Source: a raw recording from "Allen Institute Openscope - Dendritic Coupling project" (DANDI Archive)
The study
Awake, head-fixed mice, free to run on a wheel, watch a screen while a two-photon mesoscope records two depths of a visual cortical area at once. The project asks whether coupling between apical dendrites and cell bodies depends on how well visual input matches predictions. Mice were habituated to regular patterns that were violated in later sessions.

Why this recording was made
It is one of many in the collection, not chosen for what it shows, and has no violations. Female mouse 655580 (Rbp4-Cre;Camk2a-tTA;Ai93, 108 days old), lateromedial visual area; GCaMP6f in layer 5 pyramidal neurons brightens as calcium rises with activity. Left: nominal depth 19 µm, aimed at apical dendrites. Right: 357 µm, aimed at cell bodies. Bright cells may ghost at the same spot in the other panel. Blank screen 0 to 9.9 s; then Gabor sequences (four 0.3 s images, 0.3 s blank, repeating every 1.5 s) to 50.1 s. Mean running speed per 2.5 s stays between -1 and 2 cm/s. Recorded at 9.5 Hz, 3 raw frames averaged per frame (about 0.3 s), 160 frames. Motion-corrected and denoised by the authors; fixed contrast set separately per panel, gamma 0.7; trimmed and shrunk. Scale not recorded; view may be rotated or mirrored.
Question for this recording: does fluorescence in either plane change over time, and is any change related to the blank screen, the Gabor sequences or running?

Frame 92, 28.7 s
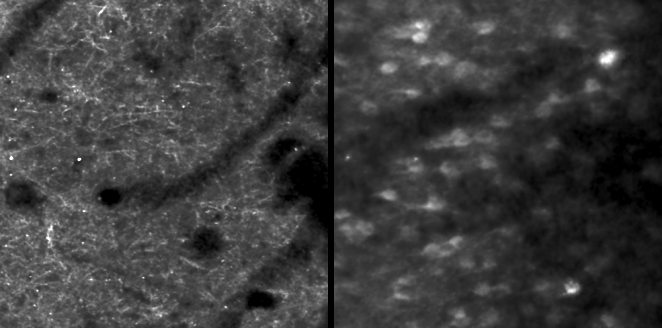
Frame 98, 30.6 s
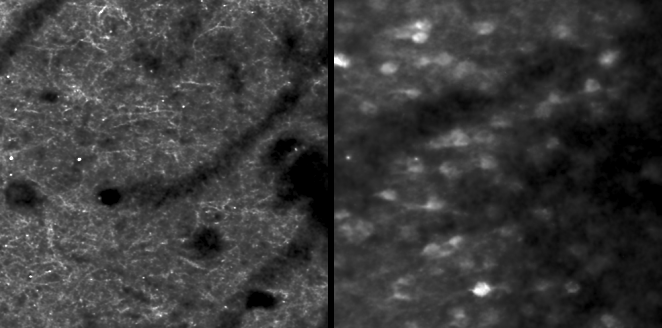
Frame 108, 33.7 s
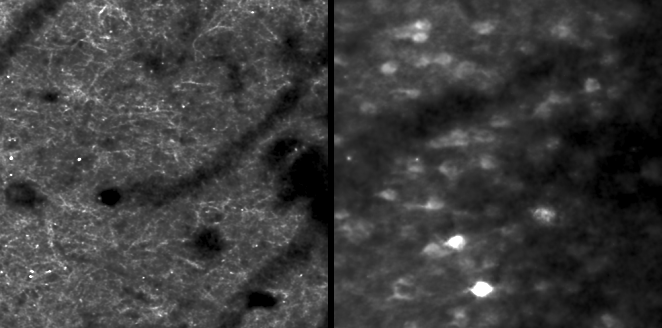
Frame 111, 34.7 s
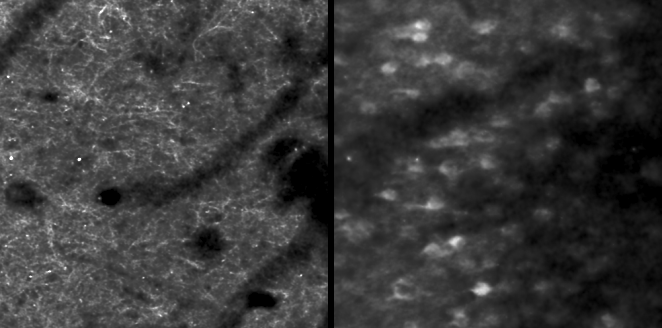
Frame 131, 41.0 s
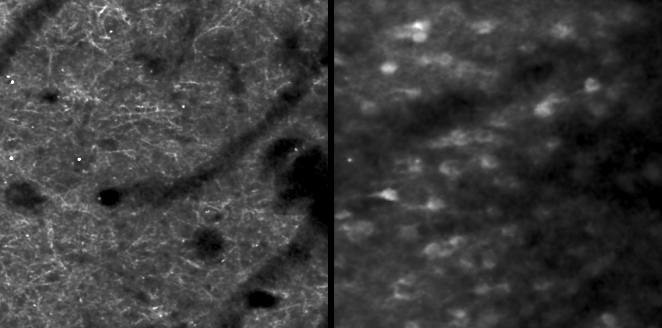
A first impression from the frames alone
Rows of puncta stay bright for seconds, overlapping in time with one soma's repeated bursting. Seen: distant punctate rows brighten from about 30.6 to 31 s, remain bright through 33.7 s and fade by about 35 s, unlike tuft branches that usually lose signal within a second. Layer 5 axons can reach layer 1 (established in motor cortex). The puncta span nearly the same interval as the soma that bursts at 30.6 and 33.7 s. Inference: they may be varicose axons firing for seconds, perhaps even a collateral of that cell, though its bursts at 11 to 13 s had no such rows.

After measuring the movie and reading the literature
Separated rows of dots glow together for seconds
Near the brain's surface, two far-apart rows of tiny dots, possibly swellings on nerve fibres, brightened together for about three seconds, and five of the same dots had done so once in a recording from the day before, without following the cell body they were suspected to belong to.

Axonal identity and a single parent fibre cannot be tested in these clips: there is no structural stack, no raw undenoised data, and one joint event per movie. Whether signals last longer in dots than in tuft branches was tested and is not significant in the main movie alone.

The first reader saw rows of dots stay bright for seconds in the superficial plane and suggested varicose axons, perhaps a collateral of a cell bursting below. The dots are real. In main, five spots in two rows, three at lower left and two at upper right, reach half height at frames 99-102, peak at 103-106 and fall by 108-111, lasting 2.5-3.8 s. Eleven spots brighten and none dims, without lateral shift, which argues against a focus change. The deep panel shows only a faint ghost of the brightest dot.

The proposed parent fails. That soma peaks at frames 99 and 108, with the dots highest between; it bursts at 36-46 without them and is silent when two of them fire at 57-66. Its own first burst spans 3.8 s at half height, so long signals are ordinary here.

The strongest evidence came from the day before, while the mouse ran. All five spots rose together once, each above 0.996 of 479 reference spots, scanning every window; none of 20,000 random sets or 11,204 sets of similar geometry matched. On the day after there was no joint event (p = 0.63). So the group recurs in one of two other movies of this mouse.

Against one axon: outside the joint event the cross-row correlations range from -0.33 to 0.58 in main and -0.51 to 0.46 on day 107, and the 57-66 event spares the third dot and the upper row. Several fibres with a shared drive, or spines, remain possible. On day 109 slow dots cluster around the only running bout.

Slow dots are 9 of 71 punctate events in main against 0 of 24 elongated (p = 0.11), and 73 of 803 against 4 of 291 over six movies, with dots in one event not independent. Averaging, denoising and shrinking could broaden events and break a dim process into dots, but are unlikely to select the same five spots on two days.

Layer 1 boutons grouped by correlation are known (PMC9247711), as are layer 5 varicosities in layer 1 of motor cortex (PMC6086213). What is left is one five-spot group recurring in a channel aimed at dendrites. Neither the record nor the passages I read of the related programme paper discuss axonal signal.

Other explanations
1. Collateral of the bursting soma: about 3%. No puncta at its f36-46 bursts, out of phase at f99/f108, silent in the day 107 event (0.10-0.13; median 0.115).
2. Axial shift: about 3%. 11 rises to 0 falls, no lateral shift, same five spots on another day. z itself is not recorded.
3. Crosstalk from the deep plane: about 3%. The deep panel holds only a faint ghost of the brightest punctum at (35,276), displaced about 5 px like ghosts of two static spots.
4. Several fibres sharing a brain-state drive: about 30%. For: weak correlation outside the events and the partial event; on day 109, 7 of 8 slow puncta peak at 20.8-25.2 s around the only running bout, 37 spots rising and 0 falling, tuft branches too. Against: no running in main at the event; day 107 runs almost throughout with one event; the exact five recur.
5. Spines or thin dendrite crossing the plane: about 20%. For: (49,271) is short and linear, on faint line-like texture; 4 of 291 elongated events are slow too. Against: no connected shaft brightens.
6. Processing: the authors' denoising, 3-frame averaging and shrinking could broaden edges, round off short processes into dots and hide dim links between them. They do not force seconds-long events (median 0.63 s in the same file; soma FWHM 0.9 to 3.8 s) and are unlikely to pick the same five spots on two days. Excerpting 480 of 37,455 raw frames limits every rate and correlation.

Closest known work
Nearest: PMC9247711 (opened by passage). GCaMP6s boutons of frontal axons in layer 1 of mouse V1, with licking, reward and engagement; boutons correlating above 0.7 are merged as one axon. Same: active layer 1 boutons in a visual area, grouped by correlation. Differs: known injected source, V1, task. Left as new: only a five-spot group recurring across two days in LM, in a layer 5 line, in a channel aimed at dendrites.
PMC6086213 (opened by passage): layer 5 axons in layer 1 of mouse M1 carry varicosities. Same: cell class and layer. Differs: GFP structure, motor cortex, no activity.
PMC10860604 (opened by passage): Rbp4-Cre GCaMP6f at 20 um taken as dendrites and tracked over days. Differs: V1; no axonal puncta in passages read.
PMC12488484 (abstract only): corticostriatal boutons tracked; boutons of one branch can diverge. Differs: striatum.
PMC10238096, PMC11281783 (abstracts only): neuromodulatory axons follow movement state. Differs: other cell types.

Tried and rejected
Bursting soma as parent: rejected. Any of 52 somatic ROIs: the best (0.87-0.89) is a crosstalk ghost; joint search over both days found only the ghost and values of 0.51-0.57. Motion: correlations with registration shifts 0.12 or less. Slow-versus-elongated contrast in main alone: not significant (p = 0.11); unchanged in direction with size cuts of 6-12 px (9 slow puncta, 0 slow elongated at each). Same group on day 109: no joint event (p = 0.63; map correlation at most 0.04). Weaker main spots: most do not recur on day 107. My earlier statement that somatic transients last about 0.6 s was wrong: 0.9 to 3.8 s. Stimulus locking: one event in about 27 sequences, not testable.

